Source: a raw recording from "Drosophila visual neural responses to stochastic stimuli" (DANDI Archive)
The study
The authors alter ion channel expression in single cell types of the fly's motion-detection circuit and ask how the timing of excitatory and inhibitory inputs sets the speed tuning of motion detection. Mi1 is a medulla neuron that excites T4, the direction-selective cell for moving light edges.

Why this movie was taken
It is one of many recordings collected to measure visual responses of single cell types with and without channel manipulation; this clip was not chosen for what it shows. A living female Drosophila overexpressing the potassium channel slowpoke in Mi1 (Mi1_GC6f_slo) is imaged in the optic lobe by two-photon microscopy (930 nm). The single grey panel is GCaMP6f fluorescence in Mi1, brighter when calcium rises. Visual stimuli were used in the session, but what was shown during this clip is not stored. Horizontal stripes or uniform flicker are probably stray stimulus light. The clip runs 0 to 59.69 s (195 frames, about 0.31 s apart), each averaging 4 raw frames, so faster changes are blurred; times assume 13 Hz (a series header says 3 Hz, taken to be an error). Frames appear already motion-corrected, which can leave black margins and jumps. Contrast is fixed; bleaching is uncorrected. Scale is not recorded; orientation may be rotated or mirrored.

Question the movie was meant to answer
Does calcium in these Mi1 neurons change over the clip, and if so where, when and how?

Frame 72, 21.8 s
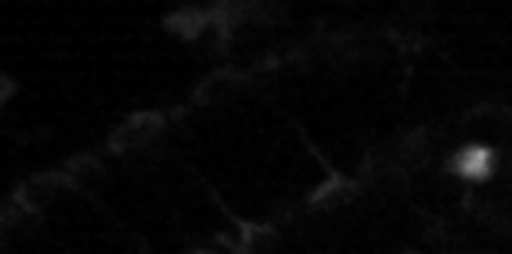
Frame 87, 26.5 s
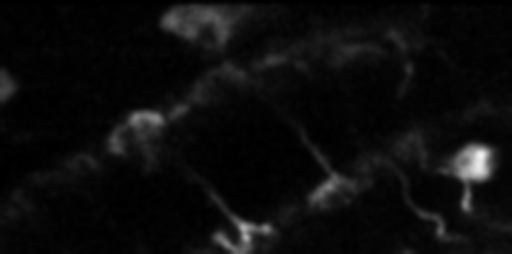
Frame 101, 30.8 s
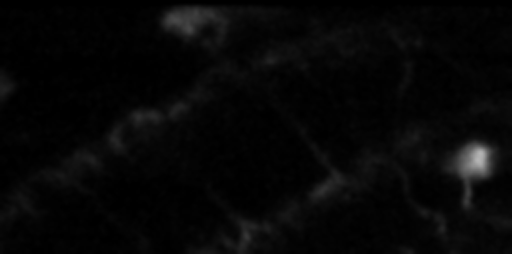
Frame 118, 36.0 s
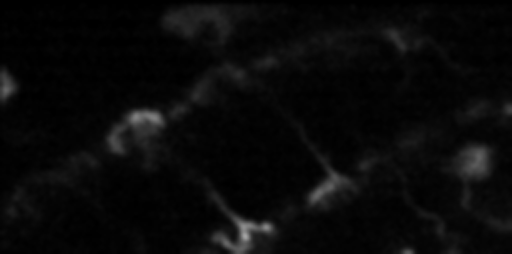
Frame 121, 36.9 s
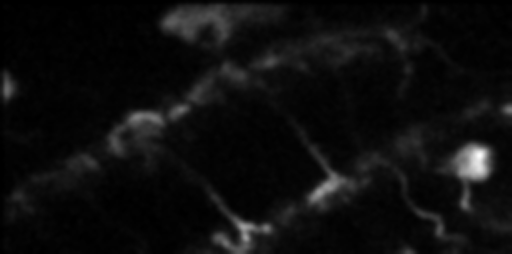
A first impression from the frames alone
Mi1 calcium rises just after the putative light-off step. The very bright body's processes fall near 21.2, 31, 41.2 and 51.1 s. Within about a second of each fall the neighbour brightens: modestly at 22.2 s, then at 31.4-31.7 s, from 41.5 to 42.5 s, and at 51.4 s. The third cell also flares at 22.5-23.1 and 31.7-32.0 s. After the fall near 11.4 s the neighbour dims instead, so this is four of five cycles. Mi1 is known as an ON cell, so a rise after light-off would be unexpected if the 10 s cycle is a full-field light step. Inference: release from an inhibitory surround, post-inhibitory rebound, or a local stimulus of opposite phase could explain it. The light-off step itself is inferred from calcium.

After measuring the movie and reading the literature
Neighbour's brightening not tied to supposed light-off
In one fly a visual neuron brightens near four of five moments when a very bright neighbouring cell was said to switch off, but it brightens that often at other moments too, so this clip gives no evidence of a response to light going off.

What cannot be tested comes first: no stimulus log is stored, the source paper could not be opened, and there are only five or six cycles in one fly. Whether light went off, and why any cell brightened, is therefore unknown.

Seen. The clip shows a very bright cell, a neighbouring Mi1 (N2), a left Mi1 (N1) and an upper right cell (N3). N2 brightens after 4 of 5 reported falls, by factors of about 1.6 to 2.8, in both inner and outer arbors. N3 does so after 2 of 5. Saturation is confined to the bright soma, and image shifts at those frames are at most about 1.8 px. These look like real calcium signals, although the dim flank also rises slightly at 31 and 41 s.

The link to the fall fails its tests. N2 has 16 onsets in 60 s, and 43% of all times pass the same rise criterion. Four of five therefore has P=0.11, and the mean rise P=0.31-0.34. Combs shifted by 2.5-2.8 s also score 4/5; shifts of one frame score 3/5. N2 rises after 3 of 8 falls picked from the bright cell's processes alone and after 1 of 4 clear population falls. At 41.2 s N1 and N3 stay bright until about 44 s. The same statistic does detect the brightening half a cycle later.

Against my reading. Five events have little power: a mean rise of 0.68 was needed and 0.38 seen. The 31.4 and 41.5 s rises are large, and 0 s shares the best count of all shifts. ShDN 019 shows a delayed excess about 2 s after its fitted falls in 14 of 32 sites, unresolved.

Other movies. A cycle of 9.9-10.3 s appears in 4 of 6 movies, clearest in the control fly, so it is probably stimulus-driven; alternating contrast epochs would explain it as well as a light step (inference). Sites rising after at least 4 of 5 falls number 0/38, 0/30 and 0/32 in the three other testable movies.

Processing. Four-frame averaging cannot create the rises but hides their order; the short excerpt favours chance patterns.

Literature. The nearest paper opened, PMC13211874, reports control Mi1 calcium returning to baseline at light-off. Nothing new remains here.

Best explanation: coincidence between frequent N2 transients and the falls, about 75%. Local stimulus timing is the main rival; surround release or rebound is possible but unsupported.

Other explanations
- Local stimulus of different phase, making these rises truly follow the falls (about 17%). For: N2's larger low-phase rises start 2.6-3.4 s after the fall in 4 of 6 cycles, so local timing may be stimulus-set. Against: no consistent phase just after the fall. Needs the stimulus log.
- True OFF response, surround release or rebound (about 5%). For: 4 of 5 reported falls, with two large rises. Against: 1 of 4 clear population falls; 0 of 3 other testable movies; control Mi1 returns to baseline at full-field light-off (PMC13211874). Needs OFF steps and centre-only and surround-only stimuli; cannot be run here.
- Motion, focus, bleed, saturation or scaling (about 3%). Shifts at event frames at most about 1.8 px; saturated pixels all lie inside the bright soma (x465-485, y149-174), none in the N2, N3, N1 or bright-process boxes. Focus change was not measured directly, but N1 does not rise with N2 at 31 s.
- Averaging and excerpting. Averaging 4 raw frames (0.31 s) cannot create the rises but hides their order relative to the fall and can move a count by one (4/5 to 3/5). A 60 s excerpt gives only five or six cycles, which favours chance patterns. Single-plane imaging could mix N2 with overlapping processes.

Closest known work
- PMC13211874, opened: nearest. GCaMP6f in Mi1 terminals; full-field ON gives a transient then a plateau, calcium returns to baseline at light offset; fast ON and slow OFF subfields. Same: cell and indicator; most columns here simply dim. Differs: known stimulus, no slowpoke, no post-offset rise reported in controls. Nothing is left as new, since the fall-locked rise is not supported.
- PMC10256145, opened in passages. Dynamic surround contrast suppresses and reshapes centre responses in medulla cells including Mi1. Differs: no rise after a neighbour's offset.
- PMC8891015, opened in passages. Mi1 voltage correlates positively with luminance. Differs: patch clamp, noise stimulus.
- PMC8371135, opened in passages. Centre-surround opponency in Tm9 and CT1, not Mi1.
- PMC8967382, opened in passages. Cites strong contrast adaptation in Mi1 (Matulis 2020, not opened).

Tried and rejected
- Random-time, comb-shift, low-state and binomial nulls, data-driven falls, subsets and one-frame shifts: no excess for N2 or N3.
- Onset count: 3 of 5 falls have an N2 onset within -0.35 to +1.0 s; 29% of comb shifts do as well.
- Stray light as a stimulus clock: background correlates only 0.30 with the whole frame, no usable step.
- ShDN 019 has a delayed excess: 21/32 and 24/32 sites by mean rise for windows starting 2.2 and 3.1 s after the fall, and 14/32 rising after at least 4/5 falls when shifted 2.2 s. This could be read as a delayed post-fall rise; fall times there are fitted and uncertain, and the window runs towards the next bright phase. Not resolved.
- N2 at 2.6-3.4 s after the fall looks more regular but was found post hoc (phase-searched P=0.037 uncorrected); not claimed.
- Ten literature searches: no report of an Mi1 calcium rise after light-off.

